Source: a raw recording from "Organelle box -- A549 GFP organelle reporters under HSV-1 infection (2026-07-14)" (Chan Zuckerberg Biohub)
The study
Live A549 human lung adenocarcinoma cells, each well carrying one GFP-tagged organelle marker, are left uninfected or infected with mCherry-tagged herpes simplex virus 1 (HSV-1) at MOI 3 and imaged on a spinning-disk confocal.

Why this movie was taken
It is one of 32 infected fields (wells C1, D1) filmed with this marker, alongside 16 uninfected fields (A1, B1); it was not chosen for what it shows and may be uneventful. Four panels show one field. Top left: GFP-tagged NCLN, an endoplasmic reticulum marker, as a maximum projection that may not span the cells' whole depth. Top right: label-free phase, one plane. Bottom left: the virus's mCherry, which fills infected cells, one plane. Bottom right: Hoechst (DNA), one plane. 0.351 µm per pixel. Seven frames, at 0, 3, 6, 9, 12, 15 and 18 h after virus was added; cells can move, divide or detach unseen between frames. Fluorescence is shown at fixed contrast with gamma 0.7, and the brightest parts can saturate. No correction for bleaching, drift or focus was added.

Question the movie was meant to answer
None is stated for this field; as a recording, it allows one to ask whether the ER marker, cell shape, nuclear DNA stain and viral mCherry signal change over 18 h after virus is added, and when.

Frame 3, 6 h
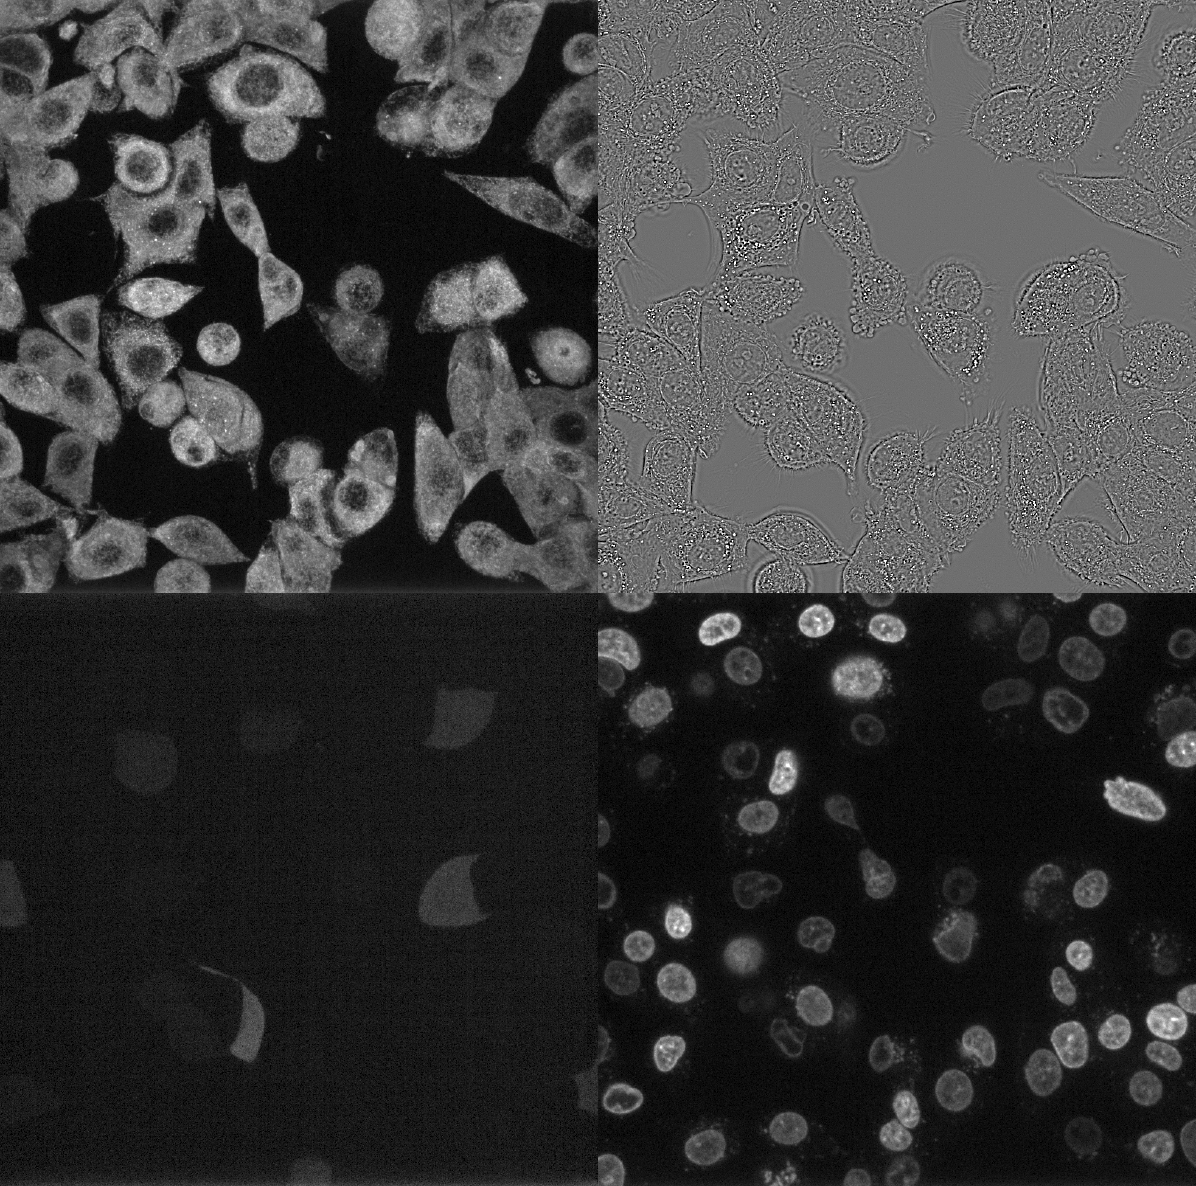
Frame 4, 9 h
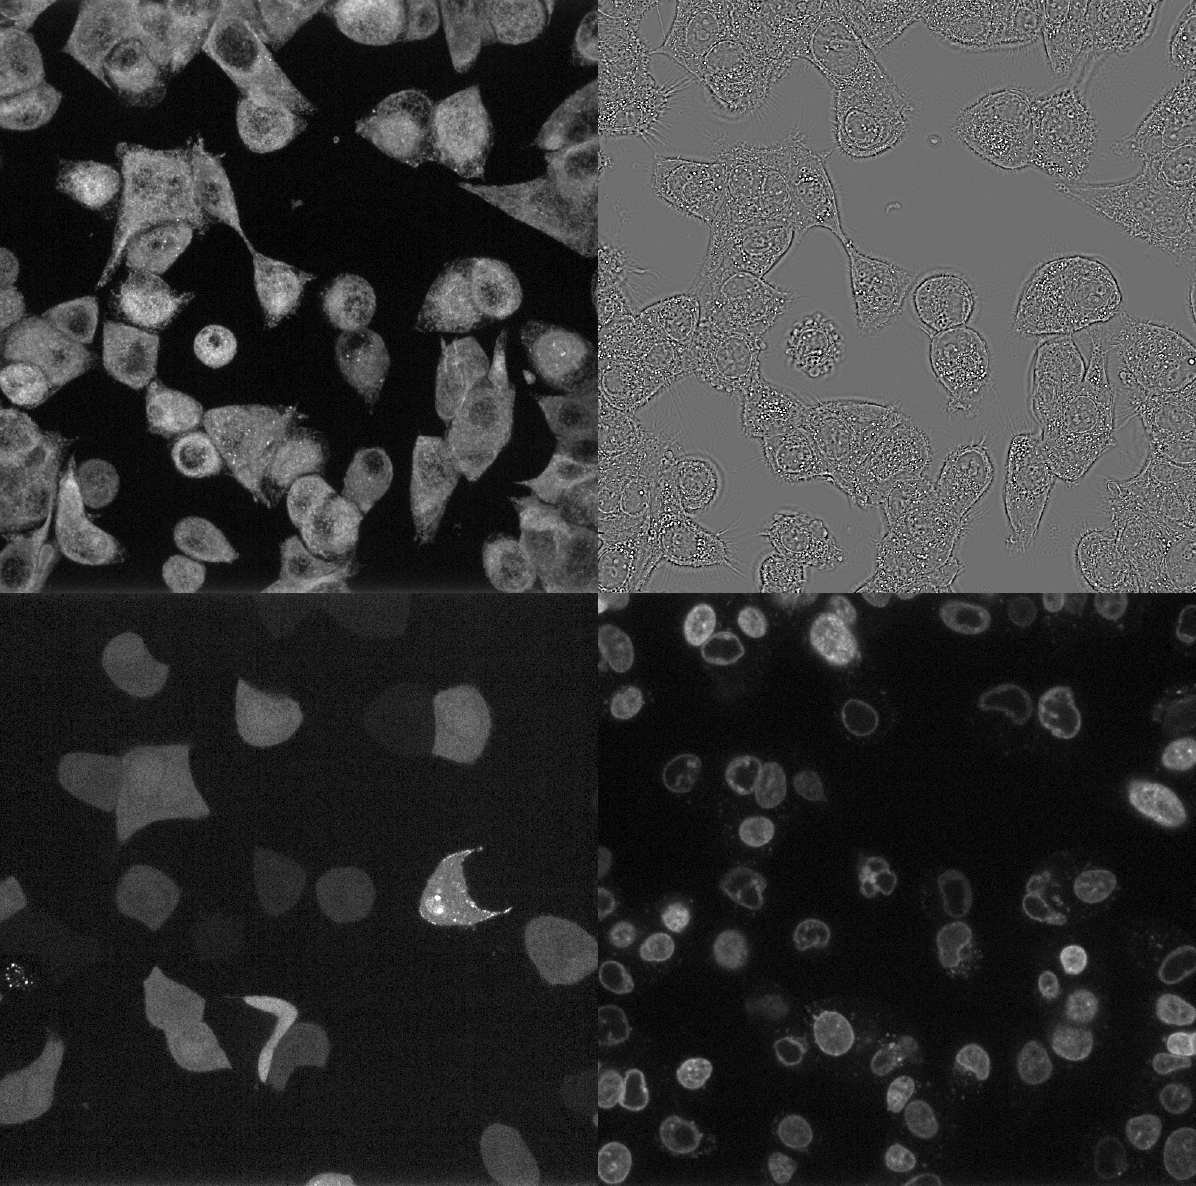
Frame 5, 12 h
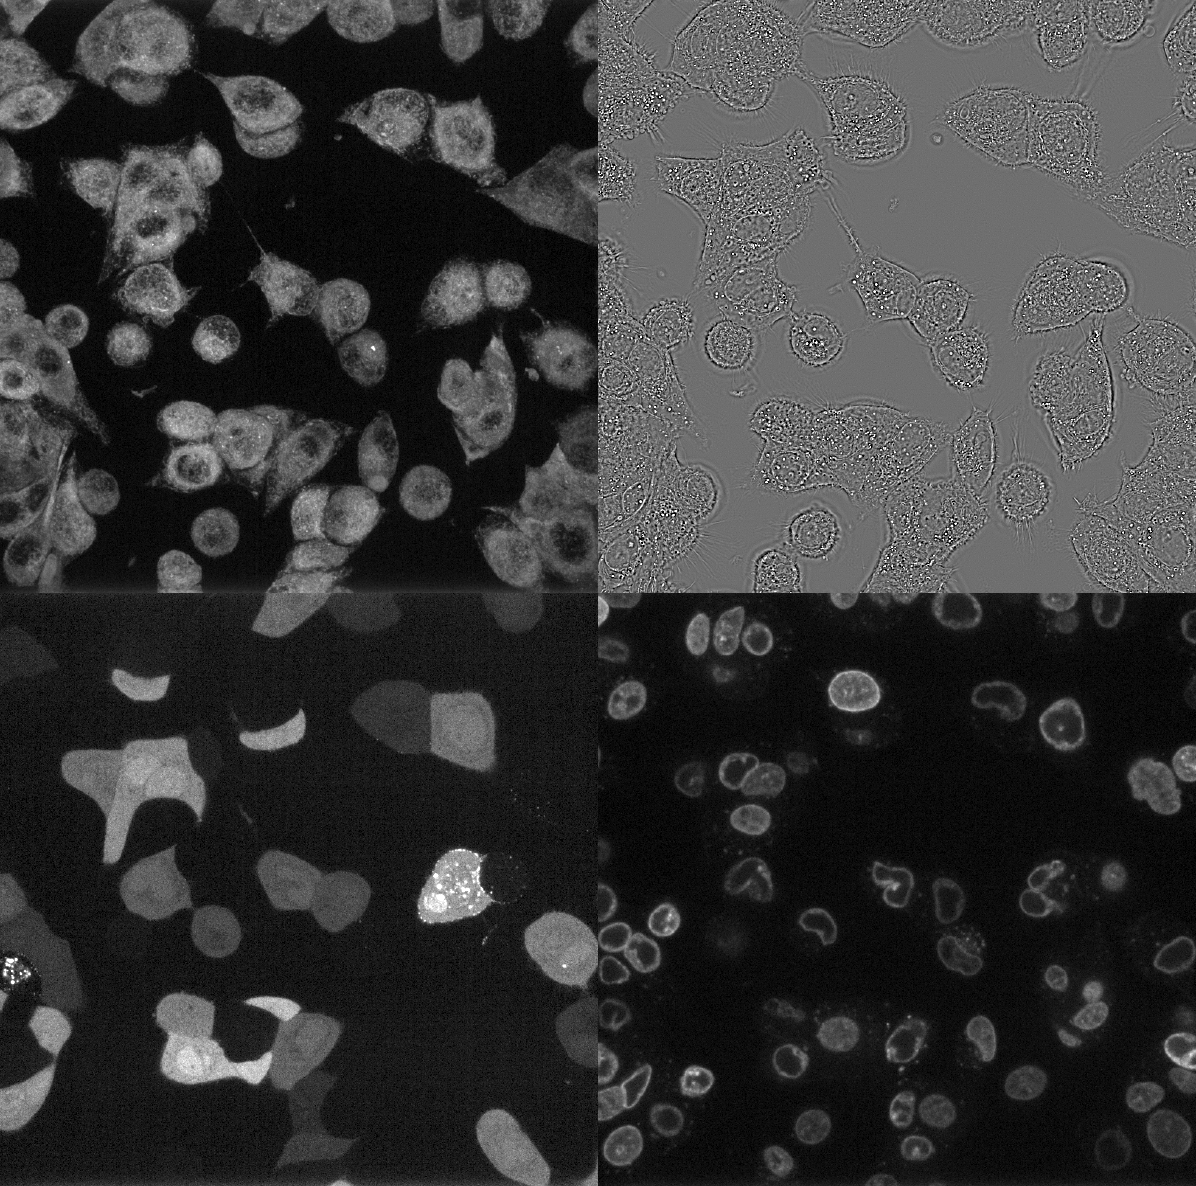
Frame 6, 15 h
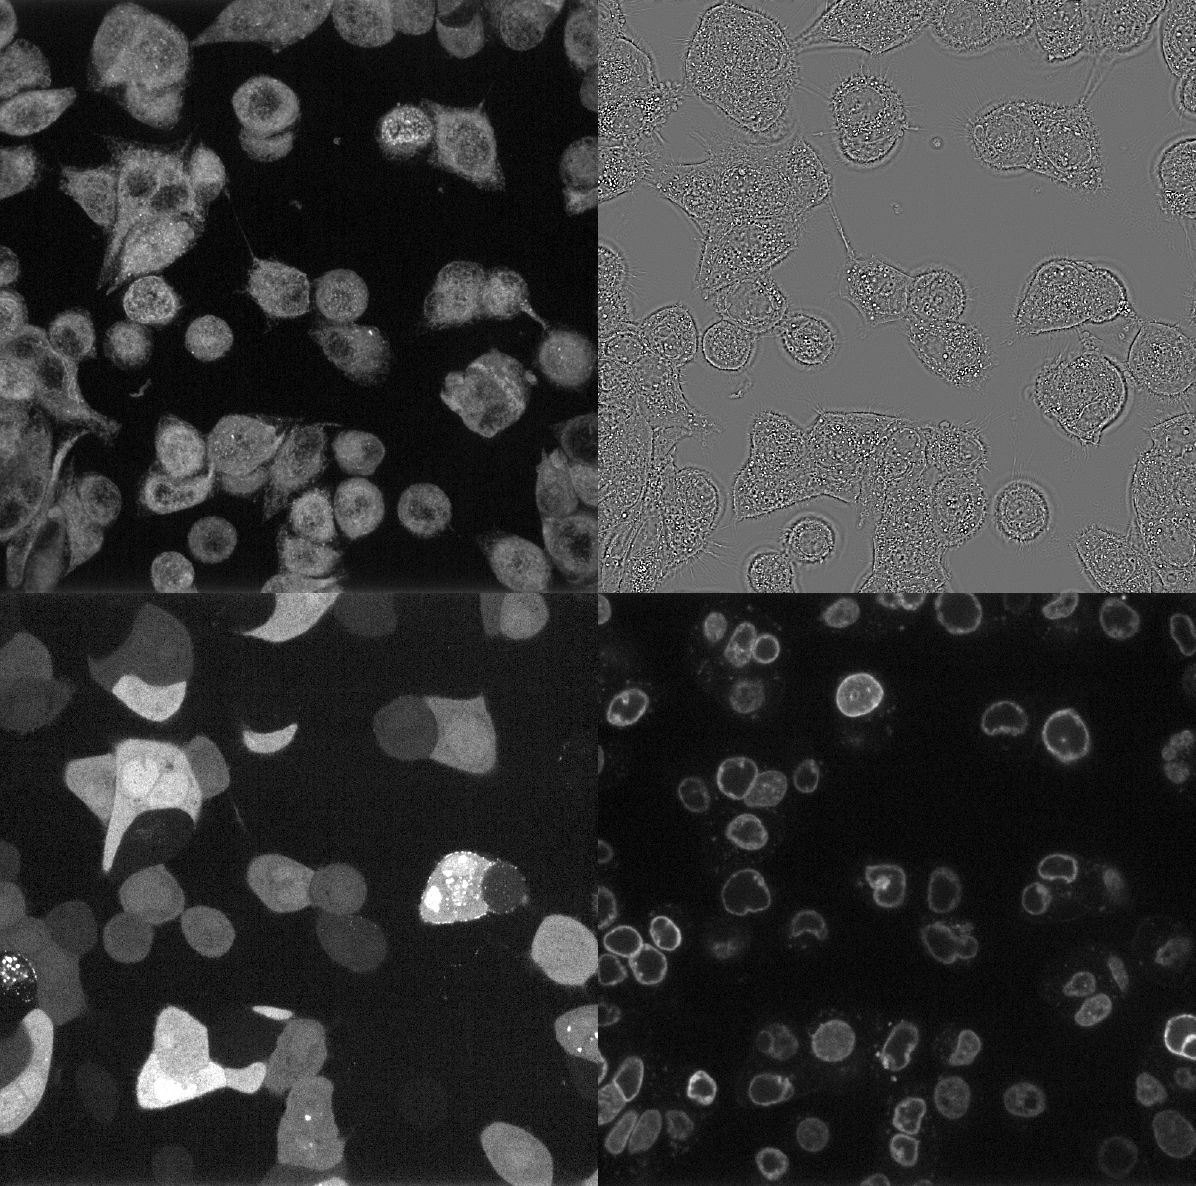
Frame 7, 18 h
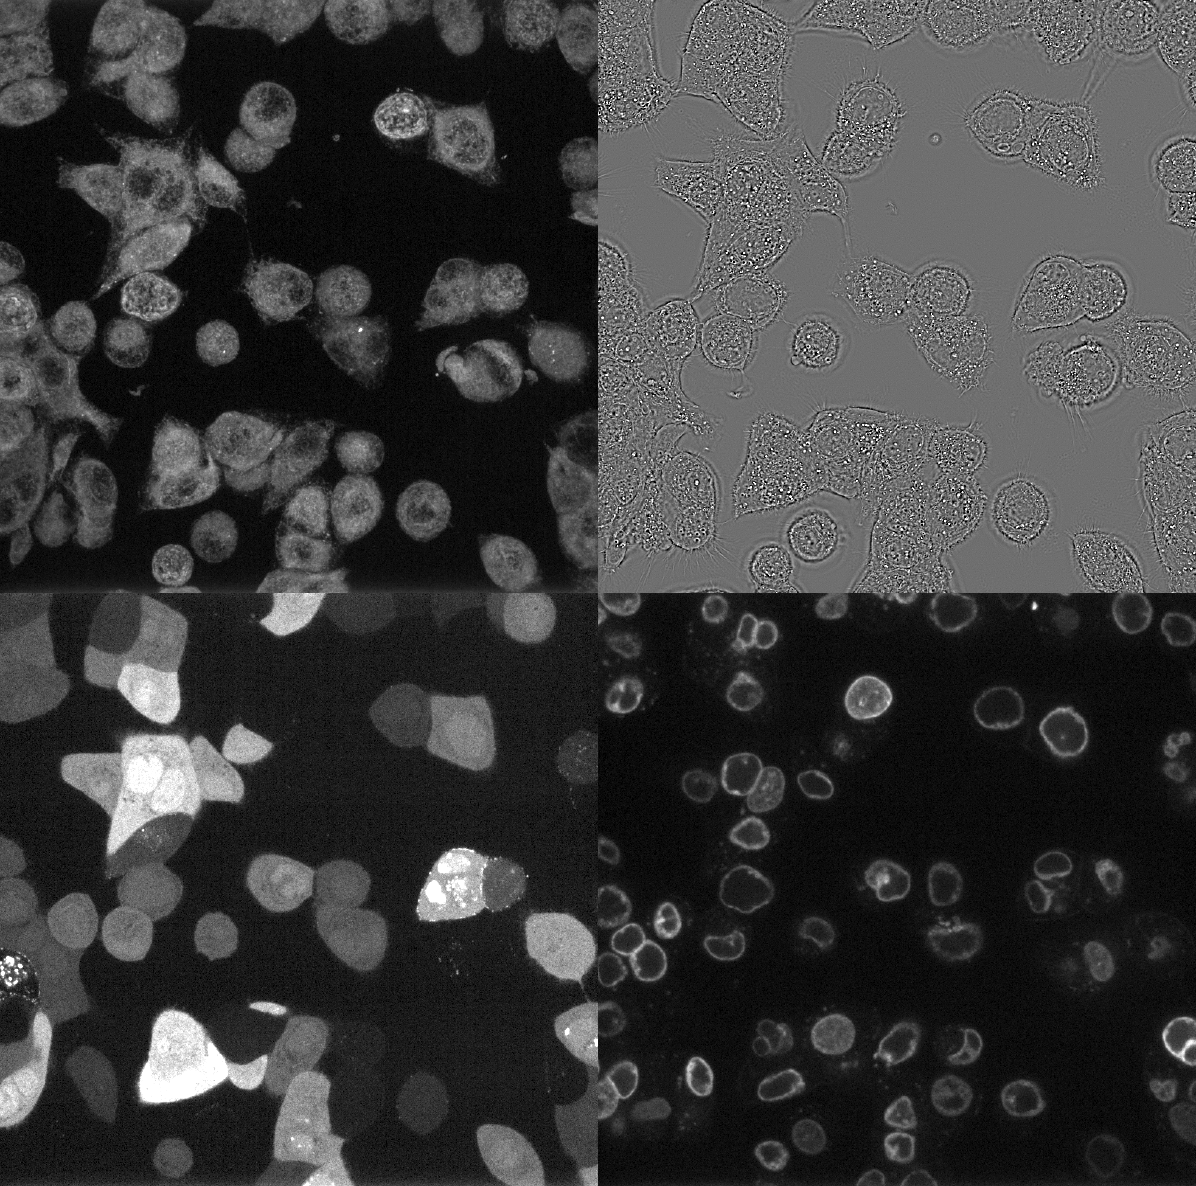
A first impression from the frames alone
Two nuclei share evenly mCherry-filled cytoplasm, but only one has emptied chromatin. Seen: at 6 h a sharp border separated a positive cell from a negative one. From 9 h one flat, evenly mCherry-filled body holds both nuclei. One nucleus is a Hoechst ring and the other stays textured to 18 h, although both gain mCherry from 12 h. Known: HSV-1 can fuse cells, and its replication compartments displace chromatin. Inference: remodelling may depend on viral genomes replicating in each nucleus, so shared viral proteins over about 9 h may not be enough. The second nucleus would then act as an internal control. Overlapping cells or the single optical plane could mimic this.

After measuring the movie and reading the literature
Fused infected cells: one nucleus stays normal-looking
In 3 of 10 hand-picked pairs of nuclei that seemed to share one herpes-infected cell body, only one nucleus had its DNA pushed to the rim while the other still looked ordinary 6 to 9 hours later; why is untested.

The tests that would settle the cause (viral DNA and ICP8 in each nucleus, a membrane marker, a Hoechst stack, a longer film) cannot be run on this archive, so the cause below is inference.

Late in HSV-1 infection host chromatin moves to the nuclear edge as replication compartments grow, giving a Hoechst ring. At 6 h an mCherry-positive cell holds one hollow nucleus, while neighbouring nuclei lie outside at background. From 9 h one mCherry body holds two touching nuclei. One stays hollow to 18 h (index 0.19-0.21); the other stays textured (0.74-0.92) while gaining nearly as much mCherry, 885 versus 964. An unfused neighbour emptied between 12 and 15 h with about a tenth of the textured nucleus's mCherry, so reporter level does not predict emptying.

Counts: of 10 shared-mCherry pairs picked by eye in four infected movies, 3 stayed discordant (main; C_1_15, same well; D_1_9, other well), 2 in D_1_9 began discordant and then matched within 3-6 h, and 5 were both rings. Automatically, 86 of 94 mCherry-positive nuclei were hollow and 4 fully textured. Of those 4, two are from the persistent pairs, one is an edge nucleus with its partner cut off, one is small. Discordance is a minority outcome. The loss of a border was seen in 1 of the 3 persistent pairs; the other two were already matched when mCherry appeared.

Against the reading: the textured nucleus has 6-9% less mCherry than the ring throughout, one cytoplasm comparison differs by 17%, and its Hoechst edge is softer than its neighbours'. These leave room for a grazing cut or unfused cells. Normal area, nuclear mCherry above cytoplasm and persistence over four frames argue against both.

Processing: GFP is a maximum projection and was not used for the claim. Hoechst and mCherry are single planes, so projection cannot have blended two nuclei, but a single plane can miss an emptied region. No averaging over time was applied. Near-saturation at 18 h can hide mCherry differences, not at 9-15 h in the target. Three-hour gaps hide the fusion itself.

Best explanation (about 50%, untested): emptying needs productive viral genomes in that nucleus. Simple delay (about 20%) is directly supported by the two pairs that caught up. mCherry sharing does not show that replication proteins are shared, so the first reader's "viral proteins are not enough" is unproven.

The nearest paper opened, PMC6832731, links compartment growth and marginalization in time; what remains new is lasting discordance within three apparently shared cytoplasms. Ten open-literature searches found no match, but cannot exclude older heterokaryon work.

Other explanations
1. Delay only: the second nucleus would have emptied after 18 h (about 20%). For: two D_1_9 pairs went from 0.26/0.72 (9 h) to 0.30/0.31 (15 h) and from 0.40/0.88 (12 h) to 0.35/0.42 (15 h). Against: no sustained fall in the target over 9 h (0.89 to 0.87; dip to 0.74 at 12 h).
2. Genomes present but silenced, or a late-stage cytoplasm that cannot support a new start (about 12%). Not separable here.
3. Apposed or overlapping cells, not fused (about 8%). For: no membrane marker; mCherry slightly lower in the textured nucleus; 17% patch difference at 15 h. Against: adjoining cells show larger steps; nuclear mCherry exceeds cytoplasm in both nuclei.
4. Plane artefact: a tilted or tangential cut of an emptied nucleus (about 10%). For: softer Hoechst edge, single plane. Against: normal area, four consecutive frames, nuclear mCherry excess, two further pairs.
5. Binucleate cell rather than fusion. Unlikely for the target (one visible nucleus in the mCherry cell at 6 h); open for pairs whose fusion was not seen, especially the matched ones.

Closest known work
Nearest opened: PMC6832731 (passages). Live Vero cells; ICP4 compartments enlarge while Hoechst/H2B chromatin moves to the periphery at the same time. Same ring phenotype and its accepted cause. Left as new: two nuclei in one apparently shared cytoplasm staying different (3 pairs); the passages show no fused cells.
PMC4038623 (opened, passages): VZV fusion mutants, IE62 and capsid stained in syncytia, cells with punctate IE62 read as early infection. Stage markers in syncytia, but two nuclei are not followed over time and chromatin is not scored in the passages.
PMC7717522 (opened, passages): VZV syncytia gain nuclei from newly contacted cells, live; chromatin state not reported there.
PMC5138200 (opened, passages): limited genomes initiate HSV-1 expression per cell; no fusion.
PMC4810564 (opened, passages): superinfection exclusion by 2 h; no fused nuclei.
PMC13757682 and PMC13556964, reviews, opened, passages: no discordant nuclei there.
PMC8537622 (opened, passages): HSV syncytia often have no more than 10 nuclei.
PMC5378911 (not opened; abstract): chromatin marginalization.

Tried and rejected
A first automatic segmentation merged neighbours and was discarded; seeded watershed and a ray-based index replaced it. The index uses hand-placed centres and its sensitivity to placement was not tested. Pairs were chosen by eye, so 3 of 10 is not a frequency. The automatic count excludes border and irregular nuclei and missed the clear D_1_9 textured nucleus. Not counted as pairs: C_1_15 near (170,390) (mCherry steps and GFP borders), D_1_12 near (265,390) (ambiguous), the D_1_9 edge nucleus, and main (455,270) (not tracked). C_1_15 near (430,210) is counted as both rings, although a GFP line remains between its halves. Patches falling on edges or a nucleus (large spread in a check: C_1_15 12 h texside, D_1_9 15 h ringside, main 12 h sides) were not used as evidence either way.

